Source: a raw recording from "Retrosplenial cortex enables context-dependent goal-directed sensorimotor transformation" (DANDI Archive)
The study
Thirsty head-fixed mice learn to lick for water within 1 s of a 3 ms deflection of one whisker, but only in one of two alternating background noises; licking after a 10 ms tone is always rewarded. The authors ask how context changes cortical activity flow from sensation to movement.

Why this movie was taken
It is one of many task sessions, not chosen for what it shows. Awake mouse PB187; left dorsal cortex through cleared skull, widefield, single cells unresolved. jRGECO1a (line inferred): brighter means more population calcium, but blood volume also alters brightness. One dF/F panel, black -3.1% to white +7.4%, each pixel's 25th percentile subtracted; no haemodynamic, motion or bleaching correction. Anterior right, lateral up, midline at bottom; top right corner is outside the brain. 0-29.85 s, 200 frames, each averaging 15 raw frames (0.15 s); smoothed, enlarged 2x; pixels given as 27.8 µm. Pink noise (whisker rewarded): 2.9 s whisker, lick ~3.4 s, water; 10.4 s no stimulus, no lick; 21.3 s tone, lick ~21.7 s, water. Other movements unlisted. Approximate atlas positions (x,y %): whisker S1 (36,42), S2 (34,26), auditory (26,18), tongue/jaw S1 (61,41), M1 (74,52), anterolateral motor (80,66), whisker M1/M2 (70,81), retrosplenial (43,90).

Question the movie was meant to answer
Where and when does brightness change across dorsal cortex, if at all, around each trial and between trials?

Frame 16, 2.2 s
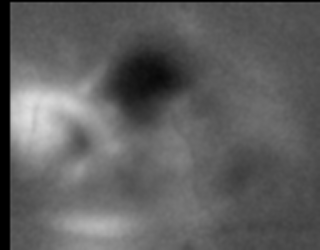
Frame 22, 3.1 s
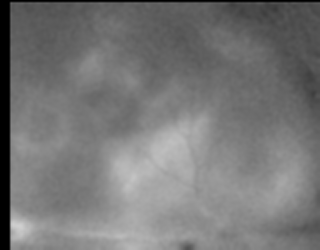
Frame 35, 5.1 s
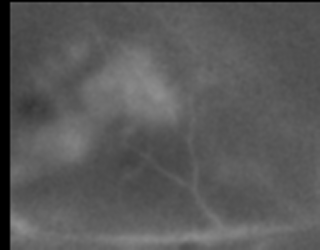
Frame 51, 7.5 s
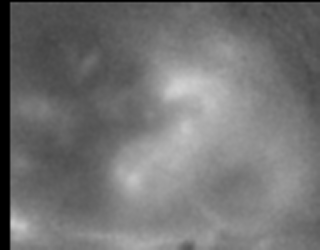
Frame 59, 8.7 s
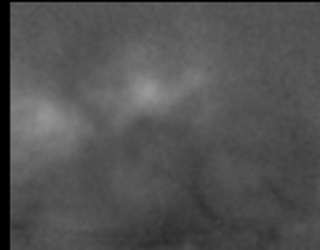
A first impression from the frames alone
One face-cortex territory makes both the deepest pauses and the strongest bursts. Seen: compact troughs lie here at 2.2, 2.5, 14.4, 15.3 and 20.4 s, and display-saturating bursts overlap the same zone at 20.0, 21.0 and 21.3 s. The centres shift somewhat but stay anterior to the listed whisker S1 position. Inference: this may be a strongly bistable node, perhaps the nose/lip representation, whose all-or-none swings set the excitability of whisker S1 next to it. The notes describe the events one by one, mostly as whisker S1/S2, and not as a single site with extreme range. A locally higher indicator level or better optical clarity could also enlarge both signs.

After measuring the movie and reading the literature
Face touch cortex flickers, but is no switch
A patch of the mouse's touch cortex next to the whisker area, probably serving the face, goes dark and bright in quick turns, but in two of three mice the limb area brightens more, and nothing shows that the patch is a two-state switch or controls the whisker area.

Untested first: no face video, units, resting fluorescence or functional face map exist here, so neither cause nor nose/lip identity can be established. Clips are 30 s excerpts, clipped by the display.

The zone lies between whisker S1 and tongue/jaw S1. The first reader's events are real: troughs at 2.2, 2.5, 14.4, 15.3 and 20.4 s and bursts at 20.0, 21.0 and 21.3 s overlap there. Trough centres range over about 1.3 mm, and the largest belongs to a wide low, so this is a territory of shifting patches.

The headline fails. In this clip the deepest and strongest tenths of pixels overlap at chance (0.10), and re-referencing to the median leaves 0.07-0.09. Deepest and strongest coincide in the face zone in 1 of 4 jRGECO1a task clips, PB176, shared with tongue/jaw. Limb has the largest range of the areas sampled in 4 of 5 jRGECO1a movies, though in this clip the face/limb ratio interval reaches 1.05. Face does vary more than whisker S1 (1.07-1.57), which favours the reader.

The mechanism is not supported. Two states are favoured at the face site in 0 of 4 clips, one a near tie. The correlation with whisker S1 peaks at zero lag in 4 of 4, and face leading is the higher neighbour in 1 of 4. Leads shorter than a frame, and effects on whisker responses, are untested.

Tempo looked distinctive: frame-to-frame change is at the 97th-99th percentile in 3 of 4 clips, 69th in PB189. But limb leads here once one three-second episode is removed, and the rank drops at coarser bins.

Could processing have made it? Percentile subtraction shifts each pixel by a constant and cannot make these swings; the overlap result survives a median reference. Averaging 15 frames blurs faster events and may hide short leads or bistability. Clipping prevents ranking depth. Excerpting matters most: ranks change between clips of one mouse. The one tdTomato clip shows slow, nearly uniform changes, so blood is a poor account, though that is another mouse.

The best account is ordinary state- and movement-related orofacial activity (about 70%). Face signal is low in 9 of 13 pre-stimulus windows (p below 0.001), which the task keeps lick-free, but 4 of 13 run the other way, including bursts before this clip's tone. Movement is inferred.

The source passages read do not describe the site. The nearest opened result is that nose and mouth S1 differ from limb areas in movement coupling and hold arousal-suppressed neurons (PMC11136495); only a weak hint about speed is left as new. Interest is low.

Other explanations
1. All-or-none bistable node (about 4%). A two-Gaussian model is not favoured at the face site in 0 of 4 jRGECO1a task clips (BIC difference -16.8, -14.1, -0.6, -11.1; PB189's -0.6 is a near tie). Bimodality coefficient 0.22-0.25 in this clip, below 0.555. The same mixture test favours two components at other sites (limb 9.3 and 43.7), so it can come out positive, though skew alone may cause that. Clipping and 0.15 s averaging weaken it.
2. Face swings set whisker S1 excitability (about 5%, causally untested). Face-wS1 correlation peaks at zero lag in 4 of 4 clips (0.63, 0.51, 0.92, 0.58). One frame to either side, whisker S1 leading is higher in 3 of 4 (0.50 v 0.37, 0.46 v 0.32, 0.83 v 0.82) and face leading in 1 of 4 (0.33 v 0.29). Leads below 0.15 s cannot be seen, and there are too few whisker trials to relate response to face level.
3. Greater expression or optical clarity (about 15% as main cause). Untested directly. Inverse pixel noise, a crude brightness proxy, correlates with SD at 0.37, -0.01, 0.50, -0.12; the two positive values go against my reading. Face noise equals its neighbours' here (0.047 v 0.046-0.049). Face range rank falls from 86th to 28th percentile between two sessions of PB187, unlike a fixed optical cause, but alignment is only by atlas position.
4. Blood volume or motion (about 5% for the compact events): disfavoured by the single tdTomato clip; vessels and midline do vary, and nothing was corrected.

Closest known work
Nearest: PMC11136495 (opened, passages), pan-cortical 2-photon imaging in awake mice. Same: somatosensory nose and mouth regions differ from limb areas, with lower arousal/movement correlations and concentrations of neurons strongly suppressed during arousal/movement. Differs: single cells; the passages read give no variance extremes, bistability or effect on whisker S1. Left as new: only a hint that this zone changes unusually fast in some clips.
PMC7026117 (opened, passages): voltage-dye spontaneous motifs in forelimb, hindlimb and whisker cortex, under anaesthesia and in quiet wakefulness, linked to evoked-response variability. Differs: method, no face site, no paired troughs.
PMC5883328 (opened, passages): arousal effects on widefield voltage differ by area (barrel cortex only hyperpolarised). Differs: no nose/lip site, averaged over events.
PMC6510533 (not opened; abstract only): ongoing widefield fluctuations account for much evoked variability. Differs: visual task, bilateral fluctuations.
PMC13313688 (source, opened): pre-stimulus correlations among listed areas only.

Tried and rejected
- Variance, percentile and range maps in six movies, skew in the main one: face site not the unique maximum.
- Overlap of deepest and strongest pixels with two baselines and three cut-offs: chance level in this clip, high only in PB176 among jRGECO1a clips. tdTomato overlap (0.79) lies at the edge of the brain. PB187's second-session map is affected by clipping and vessels.
- Bistability: none supported in 4 clips.
- Lead/lag to whisker S1: zero-lag peak in 4 of 4.
- Noise as proxy for resting fluorescence: inconsistent, limited by smoothing and 8-bit depth.
- Block bootstrap in main: SD ratio nose/limb 0.53-1.05, nose/tongue-jaw 0.81-1.12, nose/visual 0.67-1.05, nose/wS1 1.07-1.57.
- Split halves and coarser bins: the fast-change rank is unstable, except in PB176.
- Pre-stimulus face level against wS1 rise: too few trials.
- My first draft said deep troughs fall in quiet windows; counted, 9 of 13 windows are low and 4 are not, so this was narrowed.

